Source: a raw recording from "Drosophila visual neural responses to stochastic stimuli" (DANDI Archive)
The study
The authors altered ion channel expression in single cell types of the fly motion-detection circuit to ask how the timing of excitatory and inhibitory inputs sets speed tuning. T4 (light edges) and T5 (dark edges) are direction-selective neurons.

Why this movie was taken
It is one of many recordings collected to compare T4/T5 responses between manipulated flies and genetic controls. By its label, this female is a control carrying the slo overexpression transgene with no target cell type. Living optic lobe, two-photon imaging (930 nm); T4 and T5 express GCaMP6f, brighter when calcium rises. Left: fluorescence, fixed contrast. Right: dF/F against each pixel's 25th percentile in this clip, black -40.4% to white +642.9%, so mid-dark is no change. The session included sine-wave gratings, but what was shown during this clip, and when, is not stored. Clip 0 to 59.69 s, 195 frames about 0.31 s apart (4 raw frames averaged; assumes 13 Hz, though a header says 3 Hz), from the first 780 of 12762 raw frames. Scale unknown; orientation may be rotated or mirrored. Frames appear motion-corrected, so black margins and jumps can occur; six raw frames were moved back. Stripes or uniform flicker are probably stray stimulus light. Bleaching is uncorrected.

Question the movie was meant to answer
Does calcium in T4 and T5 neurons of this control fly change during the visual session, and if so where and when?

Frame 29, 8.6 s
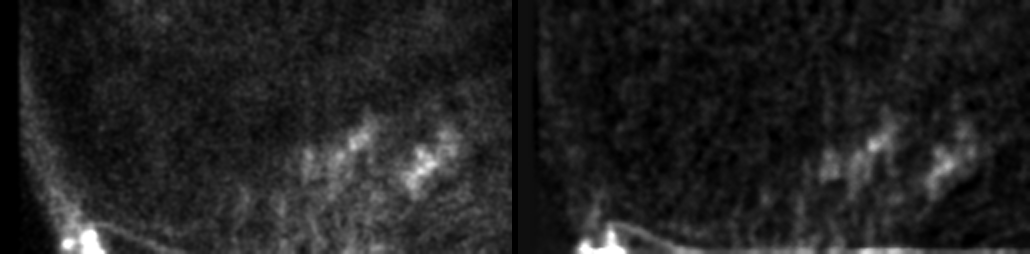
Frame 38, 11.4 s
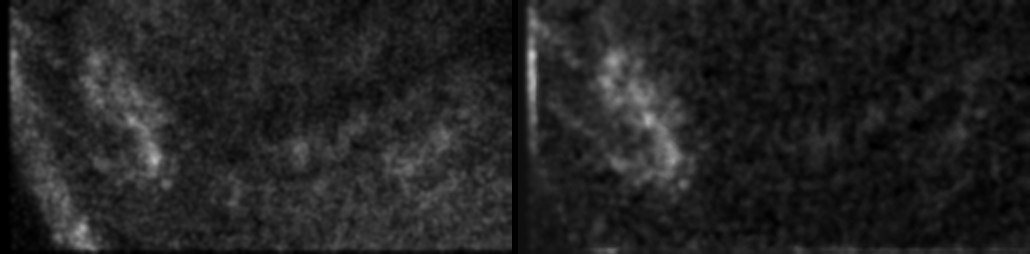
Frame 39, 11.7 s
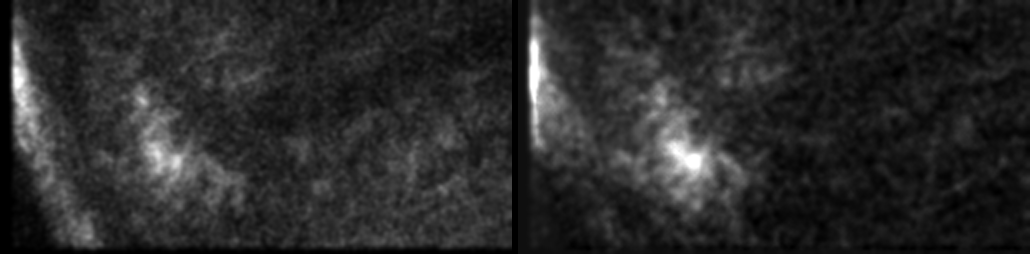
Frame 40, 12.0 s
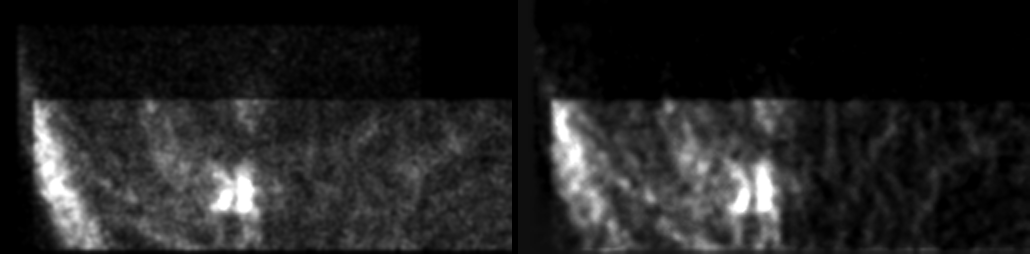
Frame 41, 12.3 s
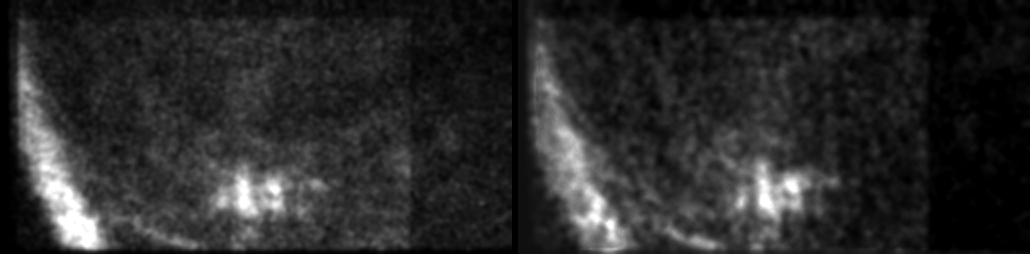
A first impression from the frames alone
Every episode starts deep or mid-field; edge-first sweeps appear only as a second phase about 3.1 s later. Seen: the first processes to rise are deep or mid-field in all five episodes (deep band 8.0 s, deep strands 20.3 s, deep cluster 32.3 s, mid and deep bands 45.5 s, deep cluster 56.9 s). The two edge-to-deep sweeps begin at 11.1 and 23.4 s, each about 3.1 s after the onset of its own episode. In the first episode the deep band leads at 8.0 s, an edge-side cluster follows at 9.2-9.5 s, and the edge-to-deep sweep comes next. Inference: an episode may hold a deep-to-edge phase followed by a return, such as a pattern that reverses, or an onset response followed by motion. This refines the notes' account of separate opposite sweeps. If the close match of the last episode to the first continues, an edge-first band should appear at about 60.0 s, just after the clip ends. The 20.3 s strands are weak, so that episode's onset is the least certain.

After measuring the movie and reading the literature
Separate moving-stimulus responses mistaken for one two-phase episode
The waves of activity crossing this fly's motion-detecting neurons are real, and two of five other flies show the same four waves at nearly the same clock times, so they most likely reflect a shared sequence of separate moving patterns and not a two-phase response made by the brain.

What cannot be tested comes first: no stimulus log, no raw frames past 780 and no unstimulated fly are available, so the cause below is inferred.

T4 and T5 neurons map visual space onto the optic lobe, and each subtype prefers one of four directions (established knowledge; abstract). A pattern drifting along the imaged axis should light neighbouring terminals in turn; one drifting across it should light fixed patches together. This clip shows both.

The sweeps are real. Edge-to-deep order is seen at 11.1-12.9 s and 23.4-24.9 s, deep-to-edge at 32.3-34.8 s and 45.5-47.4 s (rho 0.66, 0.98, -0.88, -0.94 with the spliced frame removed). Registration jumps of up to about 7 px and averaging to 0.31 s cannot produce movement over hundreds of pixels.

The reader's general rule does not hold. An edge-first second phase occurs in 2 of 4 completed episodes. The other two are deep-to-edge sweeps, followed by only 3 and 0 of 49 columns peaking. The 20.3 s start is one weak bundle, and a similar bundle near 15 s leads to no sweep. In the first episode an edge spot rises at 8.0 s, one frame before the deep regions. A coarser test favours the reader there: mid and right thirds lead the left, 8.6 against 9.2 s.

Other flies carry most weight. Two of five show all four sweeps in the same direction and within about 1.2 s of this fly; neither has motion-flagged frames. Two are partial, with 2 and 1 of 4 sweeps, and one shows none. Brightness traces align best at zero lag in 3 of 5 flies; in rec_15982234 two distant lags do as well, and rec_15982379 does not align. Shared clock times point to an external driver. In rec_15982345 the last frames match those 48.6 s earlier, and an edge-first band returns at 59.4-60 s. In the main fly the last block repeats the first after about 49 s. That supports the reader's prediction in one sister fly; in two further flies the repeat was not found.

The best explanation is a shared series of separate stimuli, probably light and dark edges in several directions. The nearest opened paper begins every T4/T5 recording with edges in four directions (PMC13211874); a similar set-up sorts T4 from T5 by edge contrast (PMC10522332). The source paper could not be opened. A reversing pattern or an onset response remains possible for the 8 s event. Nothing biologically new is left.

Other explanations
1) One pattern that reverses within each episode (reader's first option), about 0.08. For: the block then edge-first sweep recurs together in rec_15982345, and mid/right leads left in thirds at 8 s. Against: the blocks hardly travel, and 2 of 4 completed episodes have no edge-first return. Decisive test, not possible here: stimulus log.
2) Field-wide onset response followed by motion (reader's second option), about 0.12, for the 8 s event only. For: broad rise within one frame at 8.0-8.3 s. Against: blocks last about 2 s in discrete patches, and F2 is preceded only by a weak bundle. Decisive test, not possible here: stimulus log.
3) Intrinsic travelling wave or reverberation, about 0.03. Against: shared clock times in 3 of 6 flies. For: alignment fails in rec_15982379 and is not unique in rec_15982234.
4) Motion or registration artefact, below 0.03. For: shifts and splices near two sweeps in main; flagged-frame correlation with brightness 0.29-0.31 in rec_15982234 and rec_15982419. Against: sweeps survive removing flagged frames; rec_15982833 and rec_15982345 have no flagged frames and show all four.
5) Stray stimulus light, below 0.03. Against: the signal follows beaded processes and terminals.

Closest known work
Nearest opened: PMC13211874 (passages). T4/T5 recordings always start with ON and OFF edges moving in four directions, for ROI selection. Same: the practice that best explains this clip. Differs: another study, 20 deg/s, pseudorandom order of directions; no wave described in the passages read.
PMC10522332 (opened, passages): two-photon, 6-13 Hz, 930 nm, T4- or T5-dominant regions chosen by responses to light versus dark edges. Same: matching kind of set-up and an edge stimulus. Differs: no stimulus order or wave in the passages read.
PMC5047565 (opened, passages): gratings in four cardinal directions activate specific lobula plate sublayers. Same: separate direction-specific zones. Differs: no onset timing along the retinotopic axis.
PMC5582866 (not opened, abstract only): four T4 and four T5 subtypes tuned to cardinal directions.
Left as new: nothing biological; only the timing of this unlogged clip.

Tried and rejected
A 3.1 s lag as a general rule: rejected, 2 of 4 completed episodes, one resting on a weak bundle. My first count of 4 of 5 flies was too wide: without flagged frames rec_15982234 passes 1 of 4 and rec_15982419 2 of 4 sweeps; narrowed to 2 full, 2 partial, 1 none. The earlier shift ranks (1, 1, 6, 2 of 195; rec_15982379 83) counted neighbouring lags; replaced by lags beyond 2 s. Sliding search also gave hits outside the sweeps or of the wrong sign: main near 11.4 (-) and 34.8 s (+), rec_15982833 near 8.3 s (+), rec_15982234 near 36-37 s, rec_15982345 near 33.2 and 57.8 s (+); with overlapping windows and no multiple-test correction I do not interpret these. It did not recover F1 in rec_15982419 or rec_15982234. Fitting 59-60 s column by column failed because the clip ends mid-sweep (rho -0.27 in rec_15982345); that band rests on frames and lag matching. rec_15982379 has only slow brightening and is not a true negative. The first onset table crashed and was redone.

